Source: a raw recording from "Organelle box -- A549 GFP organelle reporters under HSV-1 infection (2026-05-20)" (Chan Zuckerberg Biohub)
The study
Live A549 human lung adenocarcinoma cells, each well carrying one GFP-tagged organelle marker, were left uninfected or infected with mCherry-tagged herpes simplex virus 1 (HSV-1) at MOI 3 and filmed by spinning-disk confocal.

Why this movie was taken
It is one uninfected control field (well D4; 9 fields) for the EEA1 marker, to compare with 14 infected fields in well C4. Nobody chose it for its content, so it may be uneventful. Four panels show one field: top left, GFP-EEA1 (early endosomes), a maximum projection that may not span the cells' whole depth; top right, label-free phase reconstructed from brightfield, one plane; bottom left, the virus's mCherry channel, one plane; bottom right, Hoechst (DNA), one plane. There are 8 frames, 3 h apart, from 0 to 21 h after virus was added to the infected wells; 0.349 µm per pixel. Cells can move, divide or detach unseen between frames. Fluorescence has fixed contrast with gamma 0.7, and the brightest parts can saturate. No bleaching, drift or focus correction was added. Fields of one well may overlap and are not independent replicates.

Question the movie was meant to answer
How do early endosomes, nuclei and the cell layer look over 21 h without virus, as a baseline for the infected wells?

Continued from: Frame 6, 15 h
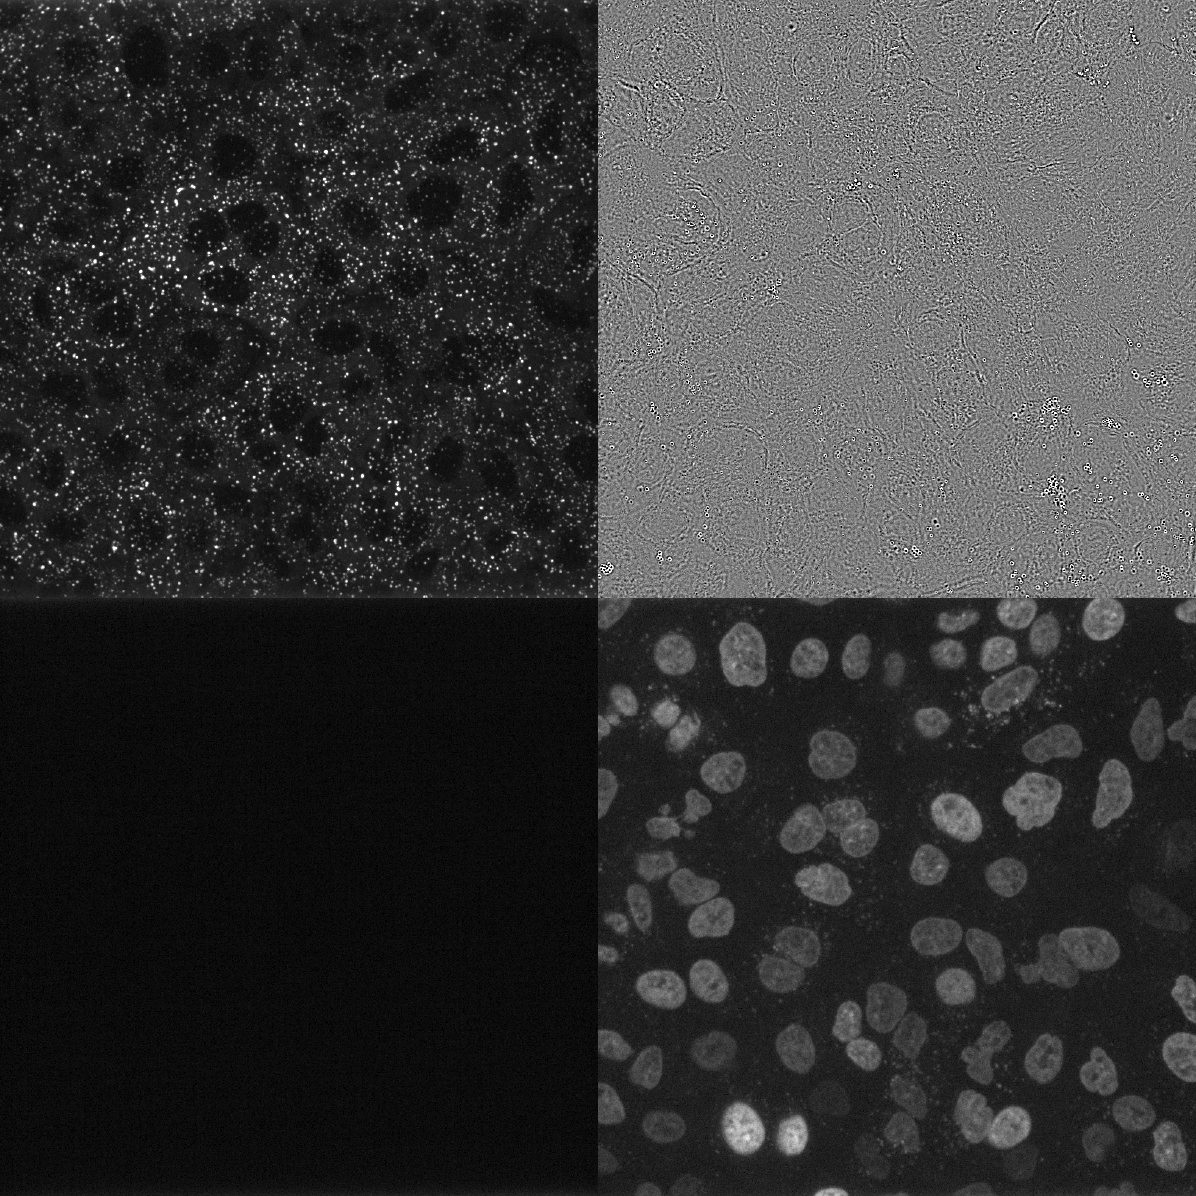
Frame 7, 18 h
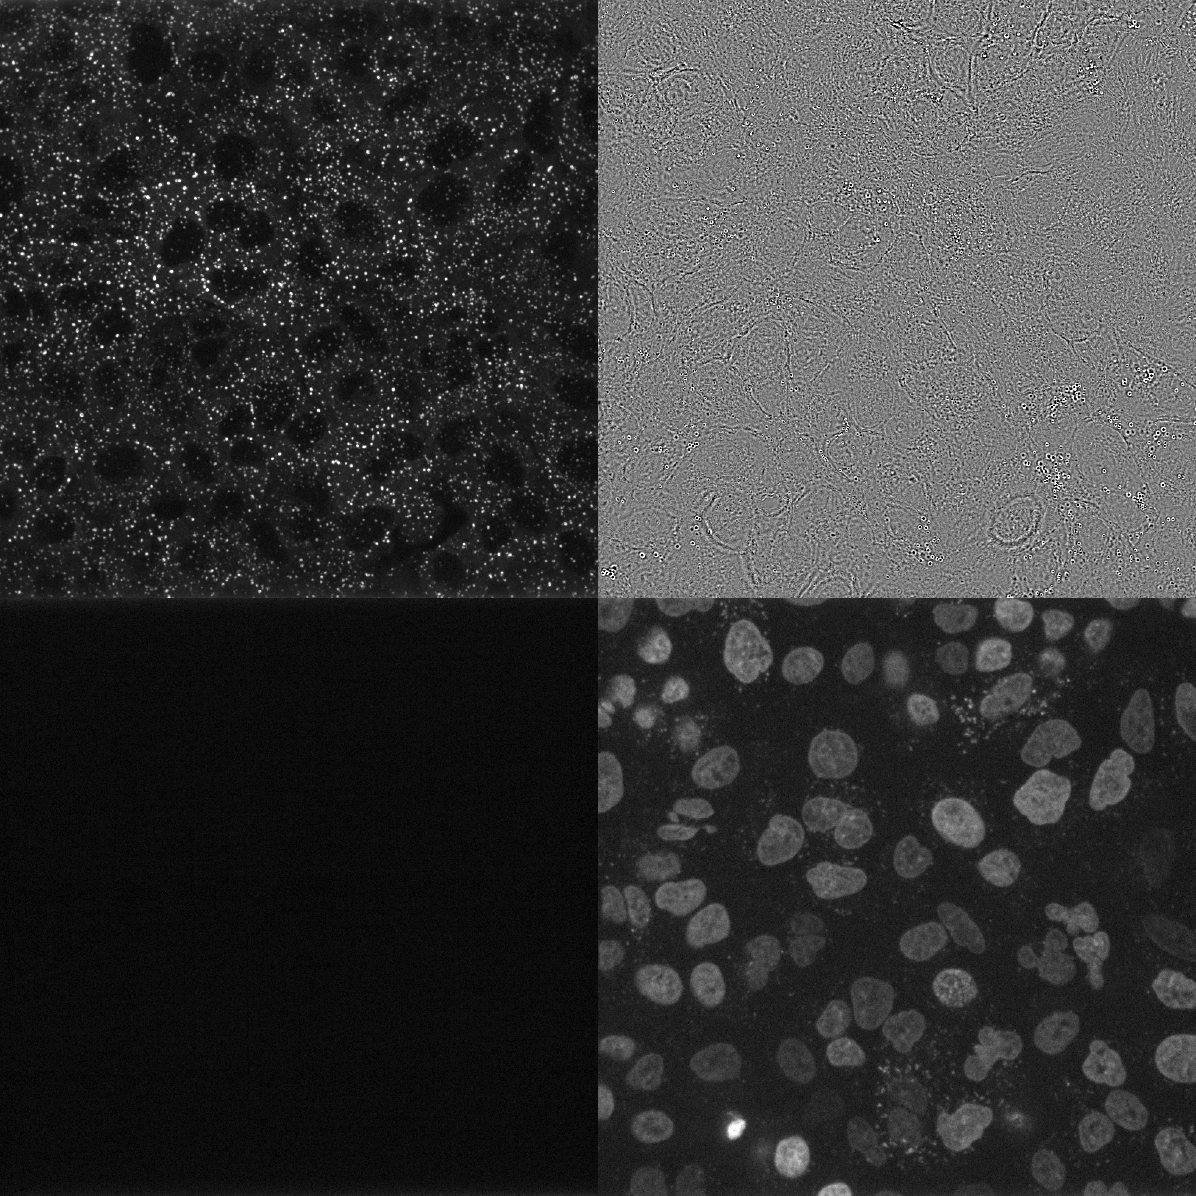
The sheet has re-entered division, so the 15 h lull was probably sparse sampling. A nucleus right of centre has gone from smooth to coarsely granular while keeping its outline, as chromosomes condense in prophase. Near the bottom, a cell has rounded up, shown by its phase ring and newly bared substrate; it keeps EEA1 puncta as dense as its neighbours', over haze that is no brighter. Its oval nucleus has become a faint smear, probably mitotic chromosomes outside the Hoechst plane. A nearby large, bright nucleus has collapsed into a tiny, saturated mass. This may be a metaphase plate seen obliquely, but a pyknotic, dying cell is equally possible.

At right, a large oval nucleus has been replaced by two multilobed ones, probably daughters whose chromosomes re-enveloped unevenly. The dumbbell nucleus persists, as do the left-edge fragments, which descend from the upper cell in mitosis at 6 h; misshapen nuclei and possible micronuclei therefore arise in uninfected divisions.

Interphase EEA1 puncta stay abundant. The Hoechst specks near the bottom, sparse at 15 h, now form a dense halo around two dim nuclei, with mCherry still blank, so they reflect cell state, dye or focal plane rather than virus.

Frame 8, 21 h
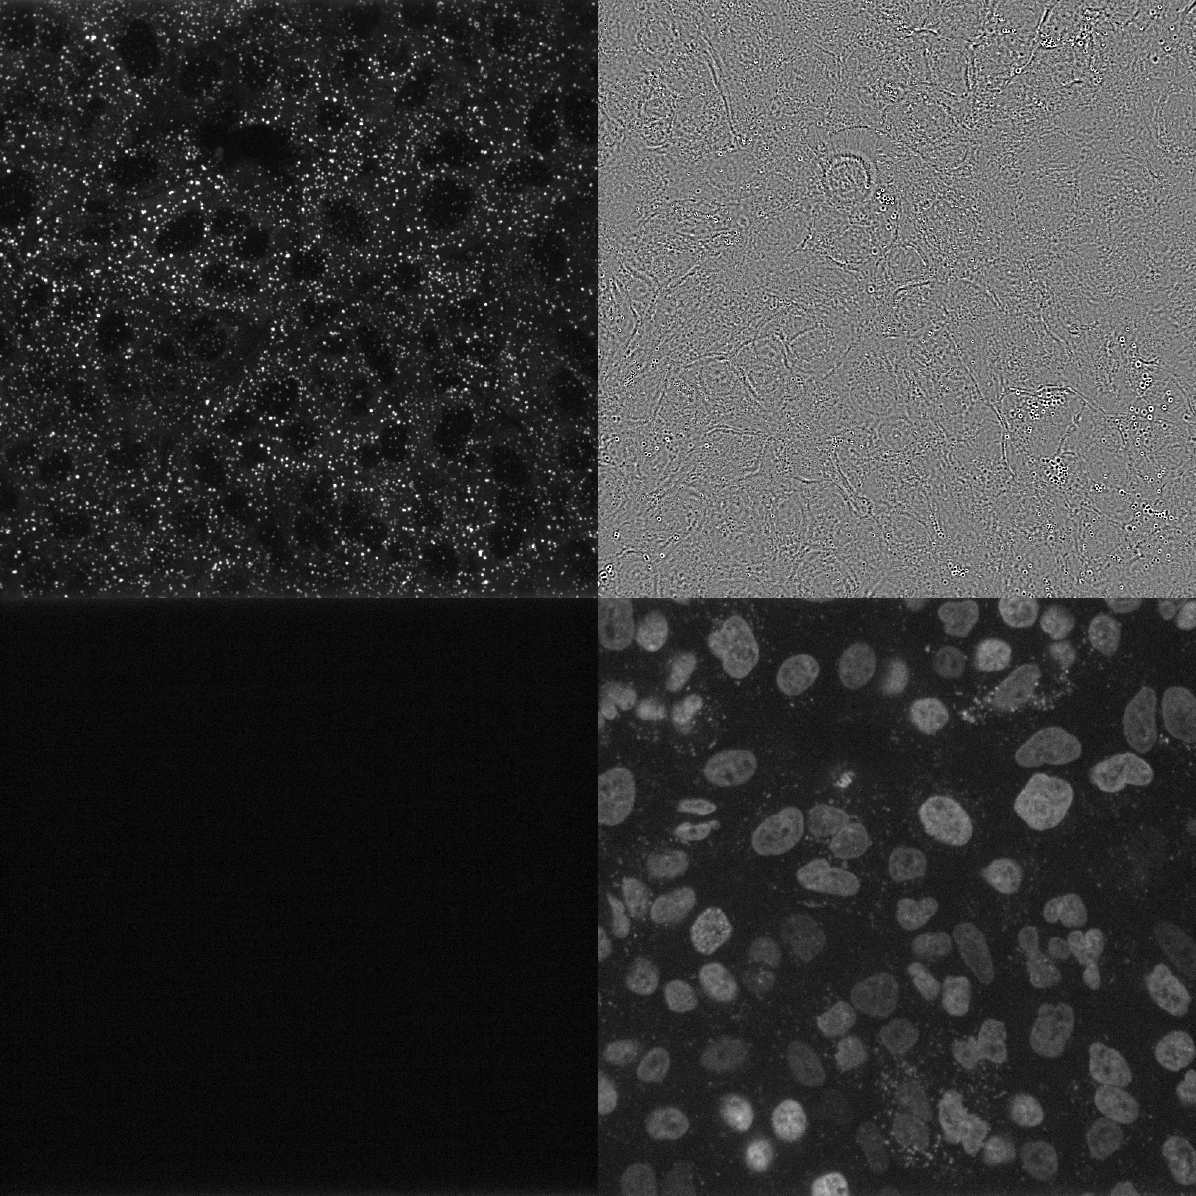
The sheet completes the divisions begun at 18 h. The tiny, saturated DNA mass has given way to two compact, bright, decondensed nuclei, so it was probably a metaphase plate, and the dying-cell alternative is now unlikely. The granular nucleus right of centre has become a close pair, supporting prophase. The rounded cell near the bottom has flattened, leaving two nuclei and re-covering the bared substrate with EEA1-bearing cytoplasm.

Division continues: above centre, a round nucleus is replaced by small condensed DNA streaks within a rounded cell, beside newly EEA1-poor space where it has probably retracted. Its stage is unclear because the Hoechst plane may miss chromosomes. Left of centre, another nucleus has turned coarsely granular, probably in prophase.

Lobed nuclei and Hoechst specks persist. With mCherry still blank, this uninfected baseline is a proliferating, almost continuous sheet with abundant, dispersed early endosomes and transient mitotic openings. Infected-well comparisons should therefore separate viral effects from mitosis and crowding.

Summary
These A549 cells form an epithelial sheet that keeps its endosomes dispersed while it grows and divides. GFP-EEA1 marks early endosomes as puncta, where Rab5 and PI3P are known to recruit it, and its unbound pool as haze. At 0 h the sheet was nearly confluent, with one cell probably in anaphase. By 3 h that cell had become two flattened, puncta-filled daughters. Mitotic cells appeared at 6, 9, 12, 18 and 21 h, with at least four at 9 h; 15 h had no clear mitotic figure, probably by sampling chance. Rounding cells lost spread area but kept discrete puncta, then their daughters re-flattened. Division, spreading and perhaps crawling shrank the central gap from about 2,100 µm² to a slit by 12 h, which filled by 15 h. Nuclei in view rose from about 50 to about 90, mostly through division, though some cells may have moved in. Late nuclei are smaller (median section roughly 170, then 125 µm²) and more crowded, and no cell death was clearly seen.

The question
The movie answers this partly, but well for a qualitative baseline. Early endosomes remain numerous, discrete and scattered in interphase cells at every time: detectable puncta go from about 3,400 to 3,800 per field while nuclei nearly double, so each cell ends with fewer puncta in a smaller area. I saw no lasting clustering, collapse or loss. Nuclei stay mostly smooth, with a growing number of lobed or small ones, and the layer goes from gapped (0–9 h) to almost continuous (15–21 h) with brief mitotic openings. The cytosolic haze dims gradually from the first interval, by about a fifth over 21 h. Two other uninfected fields of this well that stay gapped dim by a similar amount, so crowding alone does not explain it; bleaching or reporter dilution could, and it is not evidence of changed EEA1 recruitment. One field without infected cells, sampled every 3 h, cannot measure endosome dynamics, well-to-well variation or any viral effect.

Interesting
Misshapen nuclei accumulate and persist, and some can be followed back to divisions. The 0 h mitosis gave two lobed nuclei still irregular hours later, and the left-edge fragments come from the upper cell in mitosis at 6 h. This fits chromosome missegregation, possibly worsened by illuminating Hoechst, which is reported to be phototoxic in time-lapse work (PMC10509460), though crowding could contribute. I am confident of the shapes and fairly confident of these lineages, not of the cause. Lamin and centromere staining, with dye-free and unilluminated controls, would test this.

EEA1 stays on endosomes through mitosis. Mitotic cells carried about 6–9 puncta per 100 µm², close to their neighbours. Only the 0 h and prometaphase cells had brighter haze, and the prometaphase cell was already bright in interphase. Elsewhere, Rab5-positive endosomes are reported to decline as mitosis proceeds (PMC4756281). The projection may miss depth, so I am moderately sure. Full-depth stacks with Rab5 and PI3P probes would test it.

Hoechst specks surround several nuclei from 0 h, notably one at upper right, and become more numerous by 15–21 h, including near the bottom. Two other uninfected fields also gain specks. They may be dye in lysosomes, ingested DNA, mitochondrial DNA or mycoplasma. Their presence is clear, their identity unknown. LysoTracker, a mitochondrial marker, DNase treatment of fixed, permeabilised cells and mycoplasma PCR would help.

